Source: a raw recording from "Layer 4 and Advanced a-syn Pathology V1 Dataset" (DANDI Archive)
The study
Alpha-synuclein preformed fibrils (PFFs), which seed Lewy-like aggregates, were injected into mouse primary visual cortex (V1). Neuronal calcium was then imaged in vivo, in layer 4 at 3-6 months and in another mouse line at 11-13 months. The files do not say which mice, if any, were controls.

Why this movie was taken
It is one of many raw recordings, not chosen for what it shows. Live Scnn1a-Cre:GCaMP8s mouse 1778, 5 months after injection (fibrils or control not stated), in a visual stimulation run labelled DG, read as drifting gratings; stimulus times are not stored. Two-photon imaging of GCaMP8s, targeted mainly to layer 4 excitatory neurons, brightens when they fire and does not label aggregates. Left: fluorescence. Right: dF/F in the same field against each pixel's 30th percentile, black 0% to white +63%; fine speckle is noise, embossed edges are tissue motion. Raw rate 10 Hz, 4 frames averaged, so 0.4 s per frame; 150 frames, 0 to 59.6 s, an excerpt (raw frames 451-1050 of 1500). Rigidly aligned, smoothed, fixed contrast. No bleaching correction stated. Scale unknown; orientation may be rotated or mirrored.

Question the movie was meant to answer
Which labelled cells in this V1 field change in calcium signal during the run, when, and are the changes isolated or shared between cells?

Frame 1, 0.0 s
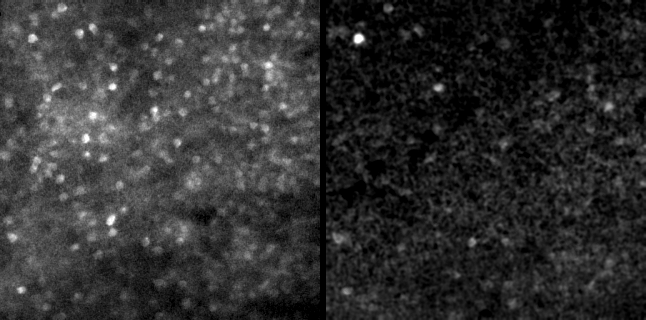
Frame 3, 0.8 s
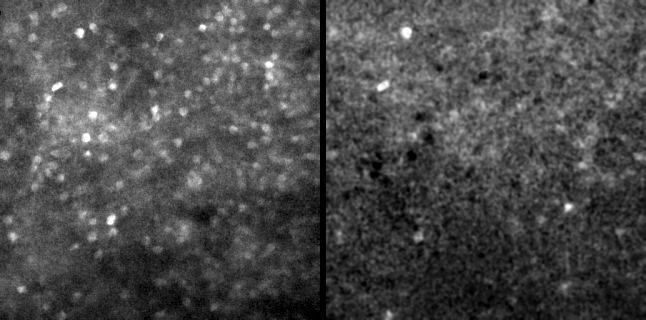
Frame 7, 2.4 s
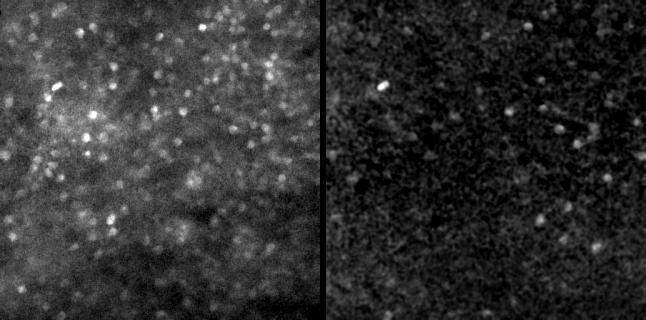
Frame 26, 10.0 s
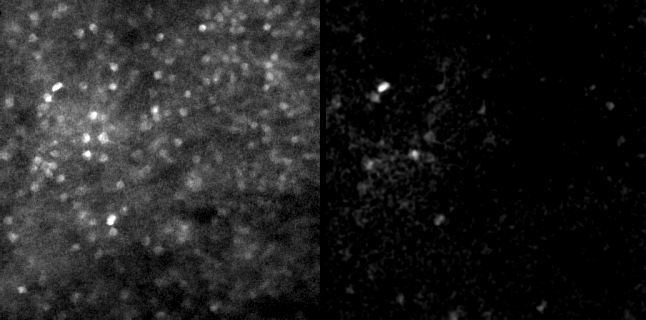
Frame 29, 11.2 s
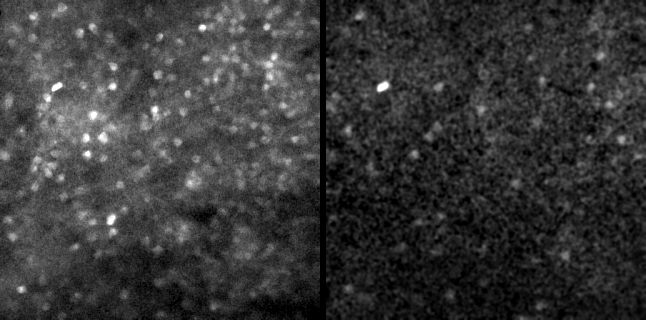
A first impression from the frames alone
Neurons fall into opposite phases of the 4 s rhythm: one responds mid-cycle, others near the cycle boundary. The left-of-centre neuron was noted near 18, 22, 26, 30, 34.4, 37.5 and 41.6 s, clustering about 2 s into a 4 s cycle counted from the first frame. The upper-left and upper-central ensemble was noted near 4, 24, 36, 48, 56 and 59.6 s, close to the cycle boundary. The diffuse signal is often low about 0-1.4 s into the cycle. Two groups roughly half a cycle apart could reflect stimulus-onset versus offset (or blank) responses, or rebound from inhibition (inference). Cells are easier to see when the diffuse signal is low, which biases the apparent phases, and 0.4 s sampling is coarse. The notes report the period but not this phase division.

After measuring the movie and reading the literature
Visual neurons fire at opposite cycle times
In one recording from mouse visual cortex, 55 of 197 detected nerve cells brightened in step with a 4-second cycle, and most of these fell into two intermingled groups brightening at nearly opposite times, probably because some answer the visual stimulus and others its end, although stimulus times were not stored.

Two tests the interpretation needs cannot be run: alignment to stimulus times, which are not stored, and folding of the full 150 s recording. A third, held-out replication of both groups in other runs, was done and failed (0 of 3).

Within this movie the observation holds. The field brightens every 4.00 s, tissue motion has no such component, and 55 of 197 detected cells are locked to that period against at most 0.5% at neighbouring ones. Of the 50 not display-clipped, 25 prefer the cycle boundary, 20 mid-cycle and 5 neither; two peaks fit better than one (BIC 157 v 188). When cells were chosen and grouped on half the cycles, 15 of 16 boundary and 8 of 8 mid-cycle cells kept their sign in the other half. One upper-left cell peaks at the boundary in 15 of 15 cycles. The groups are intermingled. The left-of-centre cell offered as the mid-cycle example is clipped for 42% of its values and locks weakly (p=0.015); (101,137) is better.

Background light is the main danger. It peaks at 2.64 s, near the mid-cycle group, and about 11-13 of 200 non-cell discs lock there too. Deliberate over-subtraction pushes cells to about 0.2-0.6 s, beside the boundary group, so some later boundary cells may be inverted background. The boundary core at 3.6-4.0 s survives: it is present uncorrected and at every coefficient. Group sizes depend on the coefficient (19 v 39 to 25 v 20), so no ratio should be quoted.

The rhythm appears in 4 of 4 grating-labelled runs and 0 of 2 spontaneous runs, so it is very probably stimulus-driven. The split is secure only here: another mouse, rec_16239301, suggests it in-sample but not held-out, and the second run of this mouse shows mainly one group. A shared phase across recordings measured from scan start is a hint only (joint p=0.0035, but one run fits better shifted by 1.9 s and no window count is significant).

The simplest account, inferred, is that some cells answer the grating and others its end or the blank. Which is which, and whether rebound is involved, is untested; two stimuli per cycle are not excluded. Offset responses in V1 are well known (PMC4537103). The record reports no such result and no source paper was found. Nothing bears on alpha-synuclein. The finding is ordinary physiology, mainly useful as a warning to score both halves of the cycle.

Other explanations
1) Neuropil handling: true cells follow the diffuse signal, over-corrected cells invert. Explains part of the mid-cycle group and perhaps the later boundary cells, since deliberate over-correction lands at about 0.2-0.6 s. It does not explain the boundary core at 3.6-4.0 s, present uncorrected and in large transients such as (64,8). About 10% as the whole explanation.
2) Visibility bias from background: affects the eye, not corrected traces; both groups remain. About 3%.
3) Rebound or release from suppression: a sub-case of the best explanation, not separable here. About 15-20%.
4) Two stimuli per 4 s, alternating directions, or long-latency onset responses: not excluded. Amplitudes show no convincing multi-cycle period. About 15-20%.
5) Intrinsic, respiratory or scanner rhythm: opposed by the exact period, 0/2 spontaneous runs and no 4 s motion. About 4%. The same-mouse spontaneous run is a month earlier and a different field, so not a perfect control.
6) Alpha-synuclein effect: untestable, injection status not stated.

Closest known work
Nearest opened: PMC4537103 (passages read): in awake mouse V1 a grating flash evokes an early response and a late one lasting about 2 s, and it refers to the well-known OFF response. Same: activity after a grating ends. Differs: brief flashes, layer 2/3, the same neurons reactivated. Left as new: only that, in one Scnn1a GCaMP8s field, locked cells split into 25 and 20 at roughly opposite phases.
PMC6971207 (passages read): Scnn1a-Cre layer 4 imaging, 3 s gratings with 5 s grey; no offset-preferring group in passages read.
PMC7092962 (passages read): most layer 4 cells respond to gratings; responses averaged over stimulus frames, offset timing not treated in passages read.
PMC5519560 (passages read): neuropil strongly modulated by gratings, as the diffuse signal here; no opposed groups in passages read.
PMC8643497 (passages read): alpha-synuclein seeding and cortical imaging; no visual stimulation in passages read.
PMC8114876 (passages read): inclusion criteria for V1 responses; no phase split in passages read.
PMC9072422 (not opened; abstract): ON/OFF luminance domains in mouse V1.

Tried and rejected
A strict event-onset detector found no phase preference (p=0.46) but missed obviously repeating cells, so it was discarded; a looser one that finds the positive control shows phase dependence. Spatial clustering of groups: none, 43% same-group neighbours v 51% expected, p=0.86. Ordered direction sequence: no convincing multi-cycle period. Motion as source: rejected. Over-subtraction: rejected for the boundary core, not for every boundary cell. My earlier wording that the boundary group aligns in all four runs is withdrawn: cells were selected by a window around that phase, and window counts are not significant in the other runs.
Processing: 4-frame averaging coarsens phase to 0.4 s but cannot make opposite groups. The clip holds exactly 15 cycles; excerpting cannot create locking absent at control periods but may misstate group sizes. A single optical plane leaves out-of-focus light, the main concern, tested above. Display clipping was handled by exclusion. Counts of borderline cells vary between permutation runs (rec_16239301: 22 then 17 unclipped).

